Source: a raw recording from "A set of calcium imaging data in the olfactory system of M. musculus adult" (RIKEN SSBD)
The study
Two-photon GCaMP imaging in living adult mice of olfactory sensory neurons and of mitral/tufted cell dendrites in olfactory bulb glomeruli, under controlled nasal airflow and odor presentation. Across the collection, airflow rate, odor, dilution and periodic versus continuous airflow vary; each movie is one trial.

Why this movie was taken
One citral trial (1:100, inferred from the file name) in a tracheotomized mouse, imaging mitral/tufted cells (dendrites in glomeruli, inferred) with GCaMP3. Artificial sniffing, one cycle per 0.6 s (inferred). Both panels show the same 509 x 509 µm field, 1.99 µm per pixel. Left: fluorescence, fixed contrast, lightly smoothed. Right: dF/F against the 48-53 s mean, blurred: black no change, red +30%, yellow +80%, white +150% or more, blue -25%, cyan -50%. 88 frames, 0.429 s apart, 3-frame running mean, cover 39.9-77.3 s of 81 s. Odor onset was not recorded; about 55 s is inferred from signals in this series. No motion or bleaching correction. Sniffs are not resolved, and fast flicker or banding may be aliasing.

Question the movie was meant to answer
Does fluorescence in this field change around citral presentation, and if so where, when and in which direction?

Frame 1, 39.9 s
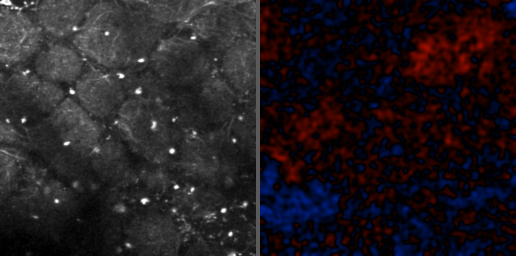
Mitral and tufted cells, the output neurons of the olfactory bulb, send apical dendrites into glomeruli, where they branch into tufts. Here the tufts probably form the rounded, finely textured territories, many roughly 70-100 µm across, separated by darker seams where juxtaglomerular cells normally sit. Brighter fibres crossing them are probably larger dendrites; the small, intense spots cannot be identified from one frame.

From other work, each glomerulus receives axons from sensory neurons expressing one odorant receptor, which release glutamate onto the tufts, while local interneurons inhibit them. Calcium entering the active dendrites brightens GCaMP3, so a glomerulus can gain signal when excited, or lose it when ongoing activity is suppressed. With the trachea bypassed, artificial sniffs control nasal airflow, which can itself drive some sensory neurons. The trial asks which glomeruli citral recruits or silences.

About 15 s before the inferred odor onset, the network is near baseline but not uniform. One upper-right region the size of a glomerulus or two sits about 8% above its later 48-53 s level, a central-left territory slightly less, and a lower-left territory about 7% below. Patches this large suggest tufts fluctuating together, probably from spontaneous or airflow-driven input, although aliased sniff rhythms or slow drift could contribute. None of this can be a response to citral if that onset is right.

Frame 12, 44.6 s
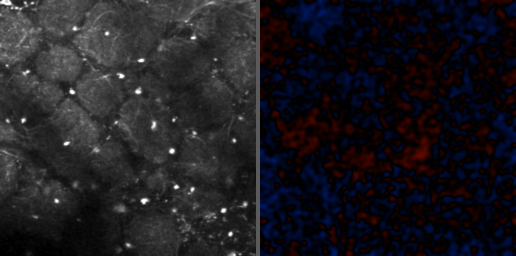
The glomerular network settles closer to its later baseline, with no sustained recruitment of any glomerulus. The large upper-right patch loses its excess GCaMP3 signal by the next frame, within about 0.4 s, and the deficit in the lower-left territory disappears in the same step, although a faint version returns. Such fast reversal argues against the slow drift I allowed for earlier. It fits tuft calcium rising and falling with brief input, or a sniff rhythm aliased by the frame rate.

Weaker fluctuations, about 5% or so, then move among glomeruli. Around 42.5 s one round central-left glomerulus rises slightly while its lower-right neighbour dips. By 44.6 s the lower part of that large central neighbour is slightly above baseline, and a territory at the top edge, left of centre, is slightly below. Their confinement to individual territories suggests partly independent tuft activity, perhaps shaped by local inhibition, but they barely exceed the flicker. This is the pre-odor variability that any citral response must exceed.

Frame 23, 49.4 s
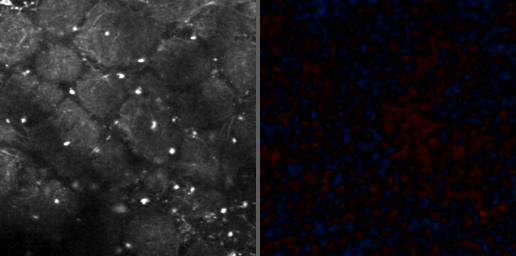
The glomerular network stays at rest: no glomerulus enters a lasting high- or low-calcium state, and the tufts and their fibres keep the same basal GCaMP3 signal. Around 46.3 s, several central and right-hand glomeruli sit slightly above baseline together. That excess has mostly gone by 47.6 s, and a shallow deficit crosses the middle of the field at 48.5 s. A change spanning several glomeruli probably reflects shared drive, such as nasal airflow, or an aliased sniff rhythm, rather than input to one receptor type.

The lower part of the large central glomerulus, raised at 44.6 s, stays about 4-7% up until 46.8 s, falls back by 47.2 s and is faintly raised again at 49.4 s. Its tufts may receive more ongoing input than their neighbours, but the change barely exceeds the flicker. A weak local rise can therefore last about 2 s without odor. The quieter map at the end is weak evidence of calmer tufts, because these last frames belong to the reference period itself. All this precedes the inferred citral onset.

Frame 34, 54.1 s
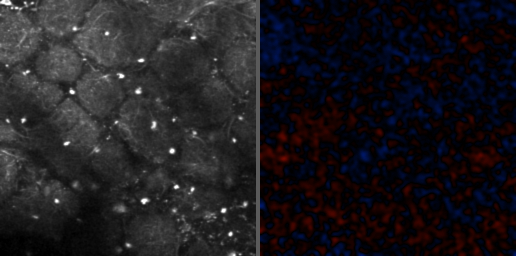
The mitral and tufted cell tufts stay at rest up to about a second before the inferred citral onset. No glomerulus holds a raised or lowered GCaMP3 signal, and tufts and fibres keep their basal brightness.

Shallow fluctuations keep changing sign. Right-hand glomeruli sit slightly high at 51.1 s, several central and left ones at 52.4 s, and by 53.2 s a weak deficit spans the centre and lower right. Reversal within about a second across several glomeruli again suggests shared airflow-driven input or an aliased sniff rhythm. The large central glomerulus also swings both ways, which weakens my suggestion that its tufts receive more ongoing input than their neighbours.

At 54.1 s, beyond the reference period, left and lower-left territories are faintly raised while the upper-left edge is faintly low. This is no larger than earlier flicker, so I would not call it an early citral response unless it persists and grows.

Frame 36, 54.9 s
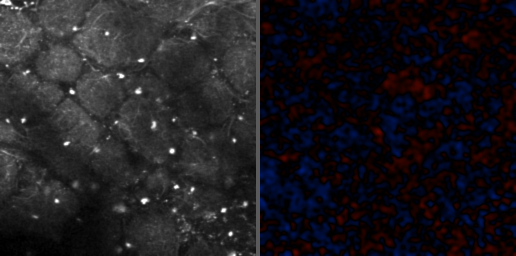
The glomerular network is still at rest at the inferred citral onset. The only local gain is in the dim patch among the central glomeruli, just above the large central one, which rises faintly at 54.5 s and reaches about +3% as a compact patch by 54.9 s. Sensory axons beginning to excite the tufts of one glomerulus could look like this. However, the lower part of the large central glomerulus rose by twice as much around 45 s, well before any odor, so spontaneous input or an aliased sniff explains it equally well. The three-frame averaging blurs any start by about half a second, so it cannot fix odor arrival.

The upper part of the large central glomerulus dips by a few percent beside it at 54.5 s, then partly recovers; local inhibition is possible, but the dip is within the flicker.

The left and lower-left excess from 54.1 s fades and gives way to a shallow deficit at the lower left, so it was not an early citral response.

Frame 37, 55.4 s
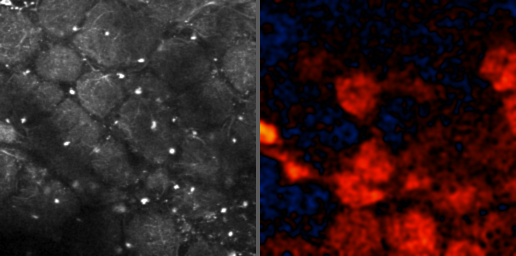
Many glomeruli now gain calcium together, the first change well above the flicker and close enough to the inferred onset to be a likely citral response. Between neighbouring frames, GCaMP3 signal rises by nearly 50% in a left-edge glomerulus (the strongest), by about 30% in a smaller territory below it, and by roughly 15-30% in the round central-left glomerulus, the lower-central territories, and others at the bottom and right edge. The fluorescence itself brightens at the left edge and central left. Sharp borders fit several receptor types recognising citral, their axons releasing glutamate onto separate sets of tufts. The weaker rise across the right could be weaker recruitment or out-of-focus dendrites. Frame averaging blurs onset and can understate the first peak, so the order among glomeruli is unresolved.

Selectivity is clear: the upper-left and large upper glomeruli stay near baseline. Deficits of about 4%, at the upper left and lower left, are too small to establish inhibition.

The patch I flagged at 54.9 s barely grew, so it was not clearly the response's leading edge.

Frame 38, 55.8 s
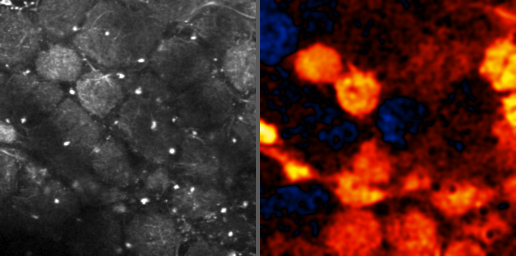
The citral response strengthens and spreads to another glomerulus. The round territory just up and left of the central-left glomerulus, only about +6% at 55.4 s, jumps to roughly +50% throughout and brightens plainly in fluorescence. Its neighbour climbs from about +17% to the same level. Since both pass through the same averaging, the upper one's rise is later or steeper, perhaps because its receptor needs more citral or another sniff. The left-edge glomerulus is already above +90%, the small lower-left territory near +75% and the right-edge pair about +60-70%, while several lower ones reach only about +30-50%, so recruitment is graded. Calcium is probably building in the tufts as successive sniffs add sensory input.

Meanwhile the upper-left edge glomerulus, the upper part of the large central one and a lower-left territory fall about 4-8% below baseline. These deficits are now more coherent and follow tissue borders, beside strongly active glomeruli, which makes suppression by local interneurons more plausible than I allowed at 55.4 s. Persistence over later frames must decide, because the drop is still shallow.

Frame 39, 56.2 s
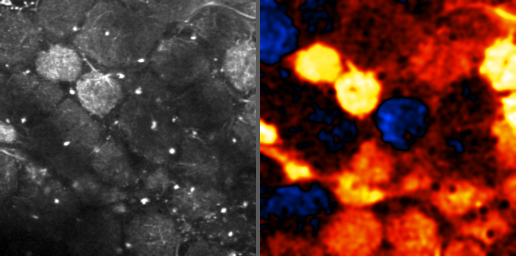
Citral now drives the glomeruli further apart: excited tufts gain calcium while others are held below rest. The central-left pair climbs from about +50% to around +100%, and the right-edge glomeruli reach about +110%. The left-edge and small lower-left ones, among the earliest to rise, reach about +115% and +100%, but by smaller steps than before. That slowing could reflect adaptation, local inhibition or saturated sensory input. The fibre leaving the upper side of the lower central-left glomerulus brightens to nearly +60%, and a curved fibre near the upper-right corner to about +65%, so calcium is probably rising in dendrites outside the tufts. The territory right of upper centre climbs towards +30%, a weaker recruitment.

The central deficit deepens to about 10% and fills a rounded area about 90 µm across, while those at the upper left and lower left persist. This strengthens suppression, probably by local interneurons, although loss of airflow-driven input could contribute; tissue motion would hardly respect these borders. What I called the upper part of the large central glomerulus is probably a glomerulus of its own.

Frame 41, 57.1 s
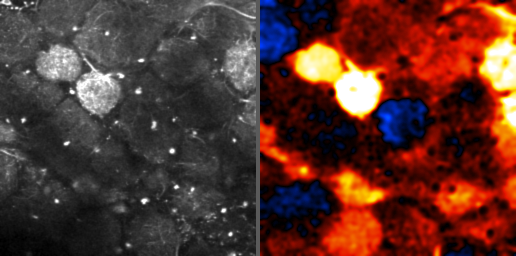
The glomeruli now separate into sustained and transient responders to citral. The lower central-left glomerulus keeps gaining calcium until most of it reaches the +150% ceiling of the map, so its true peak may be higher, and its attached fibre still brightens to above +100%. Its upper neighbour levels off near +120%, beside a right-edge pair near +125-130%. Over the same 0.9 s, the left-edge glomerulus falls from about +115% to roughly +35%, and the small lower-left territory halves. The territory below centre drops from about +36% to near baseline and the right-hand bottom glomerulus loses more than half of its rise, while the wedge between them and the round bottom-central territory hold their signal.

Since other tufts are still rising or holding, a field-wide loss of odor cannot explain these falls. Calcium entry has probably slowed sharply in those tufts through receptor-specific sensory adaptation, or through interneurons inhibiting the tufts or the sensory axon terminals. This makes saturated input, which I offered for the left edge's slowing, less likely, since it should hold the signal up.

The central, upper-left and lower-left glomeruli stay below baseline without deepening clearly; that persistence favours real suppression over flicker.

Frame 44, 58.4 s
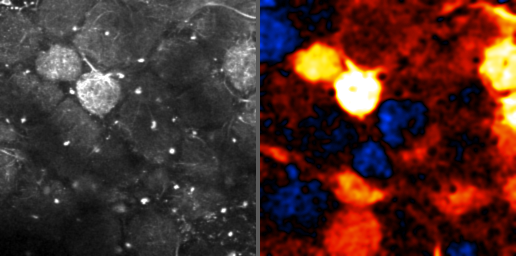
Citral's effect is now tilting toward inhibition: a glomerulus that was briefly excited falls below rest while other excitation fades. The territory just below and left of the suppressed central glomerulus, roughly 70 µm across, had reached about +36% at 56.2 s. It turns patchily low at 57.5 s, then becomes a compact, sharp-bordered deficit by 58.0 s that holds near 9% at 58.4 s. Unlike the other suppressed glomeruli, which fell without a visible rise, it goes from excitation to deficit within about 2 s. That order suggests an undershoot after brief sensory input, or local interneurons building inhibition until it outweighs the input. The central deficit persists without deepening and has retreated slightly at its lower margin.

Among excited tufts, the lower central-left glomerulus stays at the map's ceiling over most of its area, but its upper neighbour eases from about +120% to near +90%. The left-edge glomerulus and the small lower-left territory return to about baseline, and the weak territory right of upper centre loses about half its rise. These declines fit continued adaptation or inhibition, while the strongest glomerulus apparently still receives enough input to sustain calcium entry.

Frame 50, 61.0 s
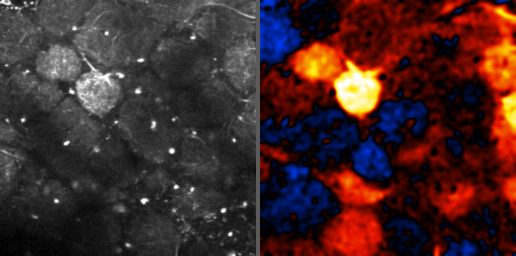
Excitation by citral is now running down slowly across the active glomeruli while inhibition holds or spreads. The lower central-left glomerulus drops to about +120%, still the strongest along with its attached fibre; its upper neighbour eases to roughly +60%, the upper right-edge glomerulus falls from about +110% to +50%, and the lower right-edge one from about +115% to +85%. The round bottom-central territory declines little, so rates differ. GCaMP3 signal usually decays within about a second once calcium is gone (decay of order 1-5 per second [PMC5138832]), so this gradual fall probably reflects continuing but weakening input, rather than abrupt odor removal. Receptor adaptation is a good candidate: in anesthetized mice, glomerular habituation after a 30 s odor pulse was traced mainly to the sensory neurons [PMC4585128]. Inhibition, a slow fall in citral concentration, or some bleaching could contribute.

The small lower-left territory, excited to about +100% at 56.2 s, has sunk to about 15% below rest, a second briefly excited territory to do so. The broad lower-left deficit beside it fluctuates without deepening, and scattered low patches left of centre merge into a very shallow band. The central glomerulus shrinks its deficit around 59.2-59.7 s, then partly refills it by 60.5 s, to less than its first depth. Its suppression fluctuates, perhaps with sniff-driven input or aliasing, but has not ended.

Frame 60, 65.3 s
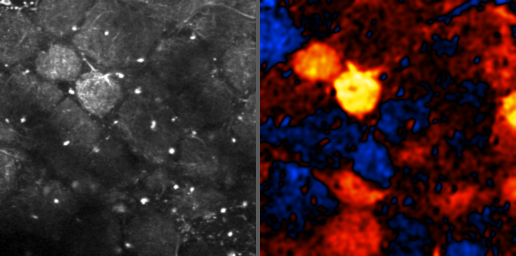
Citral excitation keeps running down, at different rates in different glomeruli, while the suppressed ones stay below rest. The upper right-edge glomerulus loses most, falling steadily from about +50% to roughly +20%. The glomerulus just below it loses only about a quarter of its signal, from +85% to about +65%. Such different rates in neighbours make local adaptation or inhibition more likely than a uniform fall in citral or bleaching as the whole cause. The lower central-left glomerulus eases from about +120% to around +90%. Its upper neighbour dips until about 64 s, then partly recovers, and the bottom-central tufts decline only a little. About 10 s after the inferred onset, calcium this high far outlasts GCaMP3's decay, so these tufts probably still receive sensory input.

The central deficit becomes shallower and patchy by 64.4 s, then partly fills in again by 65.3 s, as it did around 60 s. Inhibition there probably waxes and wanes while weakening overall, or aliased sniffs modulate it. The smaller deficit below it and the small lower-left one persist, so neither was a brief undershoot; sustained suppression or reduced basal input fits better.

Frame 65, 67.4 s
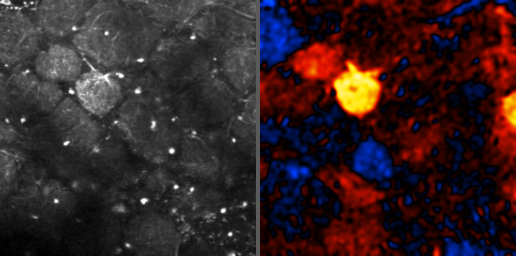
Citral's drive now appears to be weakening across much of the network. For about 1.7 s most responses change little, except that the upper central-left glomerulus slides from about +50% towards +40%. Then, between 67.0 and 67.4 s, several weaker responses fall together: the bottom-central glomerulus and the wedge-shaped one above it lose about half of their GCaMP3 excess, and the lower-right territory nearly reaches baseline. In the same step the central glomerulus loses its deficit, and the broad lower-left one breaks up.

Because excitation and suppression relax together, bleaching or a uniform brightness drift is unlikely. Citral may be leaving the nose, withdrawing sensory input and the inhibition it recruits, although an aliased sniff could produce one such step, and the central deficit has refilled before.

The strongest central-left glomerulus stays near +85% and the lower right-edge one near +60%, perhaps because their receptors still respond to less citral. The compact deficit below centre, the small lower-left one and the upper-left one also persist, so recovery is incomplete.

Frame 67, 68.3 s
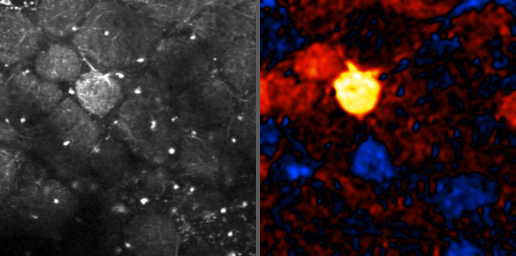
Citral's drive now collapses across most of the remaining excited glomeruli, which strengthens the view that odor is leaving the nose. The lower right-edge glomerulus loses GCaMP3 signal at each step, from about +60% to roughly +20% in 0.9 s. That is about as fast as GCaMP3 clears once calcium entry stops, so my suggestion that its receptor still responds to less citral looks wrong. The weaker right-edge and bottom-central excitation fades to near baseline. Suppression lifts in the same step: the upper-left deficit shrinks from about 14% to 3%, and the central glomerulus now sits slightly above rest.

The lower central-left glomerulus does the opposite, rising by about 20 percentage points to above +100%. Bleaching or drift cannot explain that split; its tufts probably still receive input and may be partly freed from inhibition. The territory to its left also gains modestly, to about +19%, possibly disinhibition or an odor-off response.

A new shallow deficit fills a lower-right territory that was excited earlier, perhaps an undershoot as input ends. The compact deficit below centre persists, as does the small lower-left one, so the low state of these briefly excited glomeruli outlasts the suppression elsewhere. Aliased sniffs could still contribute to the smaller changes.

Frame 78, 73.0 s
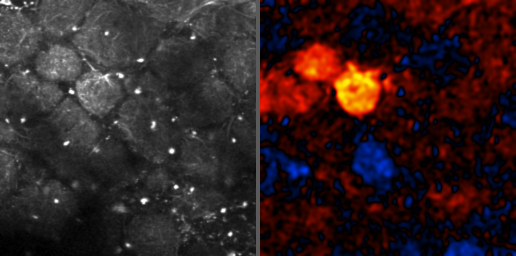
The network settles into an aftermath confined to a few glomeruli: most tufts are back near rest, but three central-left neighbours stay excited and three small territories stay low. The lower right-edge glomerulus loses its last excess by 69.1 s, completing its fast collapse. The lower central-left glomerulus instead runs down gradually, from about +110% to roughly +60%, and its attached fibre dims with it. That is too slow for GCaMP3 clearance alone, so its tufts probably still receive input, from citral lingering in the nose or from sensory neurons that keep firing.

The territory to its left holds near +20%, so its gain at 68.3 s was not a brief off-response. Its upper neighbour brightens to about +40% over the last 0.9 s, opposite to the strongest glomerulus, but could fall back. The formerly suppressed central glomerulus peaks about 10% above rest at 69 s and then fades, a possible rebound from inhibition.

The compact deficit below centre, the small lower-left one and one at the bottom edge persist near 12-20%. All three were excited at first, favouring a lasting after-effect such as inhibition or reduced basal input. The lower-right deficit disappears by 69.1 s, and part of that area later rises weakly, so my undershoot reading there is doubtful; fluctuation or aliasing fits as well.

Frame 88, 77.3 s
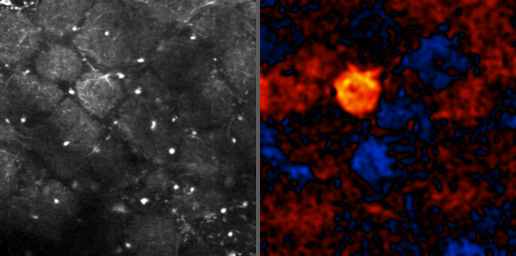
The last citral-excited tufts are still slowly losing calcium, and about 22 s after the inferred onset the network has not fully returned to its pre-odor state. The lower central-left glomerulus rises slightly, to about +65% at 74 s, then eases to roughly +45%, its attached fibre fading too. That remains too slow for GCaMP3 clearance alone, so weakening input from residual citral or still-firing sensory neurons is likely. Its upper neighbour falls below +20% by 75.2 s, partly recovers and fades again: the brightening at 73.0 s was a fluctuation. The territory to the left stays weakly raised.

The compact deficit below centre barely changes, near 12%, outlasting most excitation, which fits lasting inhibition or reduced basal input; local baseline drift could also contribute. The upper right-edge glomerulus, back at rest since 68 s, climbs again to about +18% around 75 s and is still near +10% at the end, more sustained than the pre-odor flicker; renewed spontaneous or airflow-driven input is possible. At 77.3 s shallow deficits appear in the central glomerulus and become more coherent right of upper centre. One frame cannot separate renewed suppression from aliased sniffing.

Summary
Each glomerulus gathers sensory axons carrying one receptor type, which excite mitral and tufted cell tufts while local interneurons restrain them; this is known from other work. GCaMP3 reports the resulting tuft calcium.

From 39.9 to 54.9 s the tufts only fluctuated, by less than about 10%, sometimes across whole glomeruli, probably from spontaneous or airflow-driven input or aliased sniffs. At 55.4 s many glomeruli gained calcium together. By 57.1 s most of the lower central-left glomerulus reached the +150% ceiling of the map, its upper neighbour and the right-edge pair about +115-130%, while the left-edge glomerulus was already falling. Central, upper-left and lower-left glomeruli dropped below rest from about 55.8 s without a visible rise. A glomerulus below centre was excited first, to about +36%, then fell below rest by 58.0 s. Excitation then ran down at different rates, probably through adaptation or inhibition. Between 67.0 and 69.1 s most remaining excitation collapsed, and suppression in the central, upper-left and broad lower-left glomeruli lifted, probably as citral left. At 77.3 s the strongest glomerulus was still about +45% and the one below centre still about 12% low.

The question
Yes, fluorescence changes in both directions, in distinct glomeruli. Rises first appear at 55.4 s at the left edge, central left, lower centre and right edge, and peaked around 56-58 s (57.1 s shows this best). Three-frame averaging leaves the true start uncertain by about 0.4 s. Falls formed in the central, upper-left and lower-left glomeruli from 55.8 s, about 7-15% deep, and lifted by 68.3 s. Below centre, in a small lower-left territory and at the bottom edge, falls followed brief excitation and lasted to the end. Most other responses had faded by 69.1 s.

The movie answers where, when and which direction clearly for the strong responses, but only partly for weak ones: the upper-right fluctuation at 39.9 s is as large as some of them. Attribution to citral rests on an inferred onset, in one trial without a blank.

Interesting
1. Two touching central-left glomeruli differ in time course: the lower rises longer, regains about 20-30 percentage points as other responses collapse near 68 s, and stays active to 77.3 s, while the upper peaks near 57 s and mostly fades. Their receptors may differ in citral sensitivity or adaptation. The difference is clear; its cause is not. Test by repeating trials across dilutions while imaging sensory axon terminals.

2. Low states come in two kinds. Central and upper-left glomeruli fall directly and recover around 67-68 s, as if inhibited while odor is present. The glomerulus below centre and the small lower-left one are first excited, turn negative within about 2-3 s and stay low to the end. That could be slow, lasting inhibition or reduced basal input. I am confident of the sequence and moderately confident the low state is real suppression, since focus or baseline drift remains possible. Test with blank trials, longer recovery, and local GABA receptor block.

3. Right-edge neighbours decline differently: from about +110-115% at 58.4 s, the upper falls to about +20% by 67.0 s, while the lower still holds about +60% until 67.4 s, then collapses within about 1-2 s. The lower may follow odor presence more closely while the upper adapts. I am moderately confident. Test with recorded odor timing, varied pulse lengths and imaging locked to sniffs.

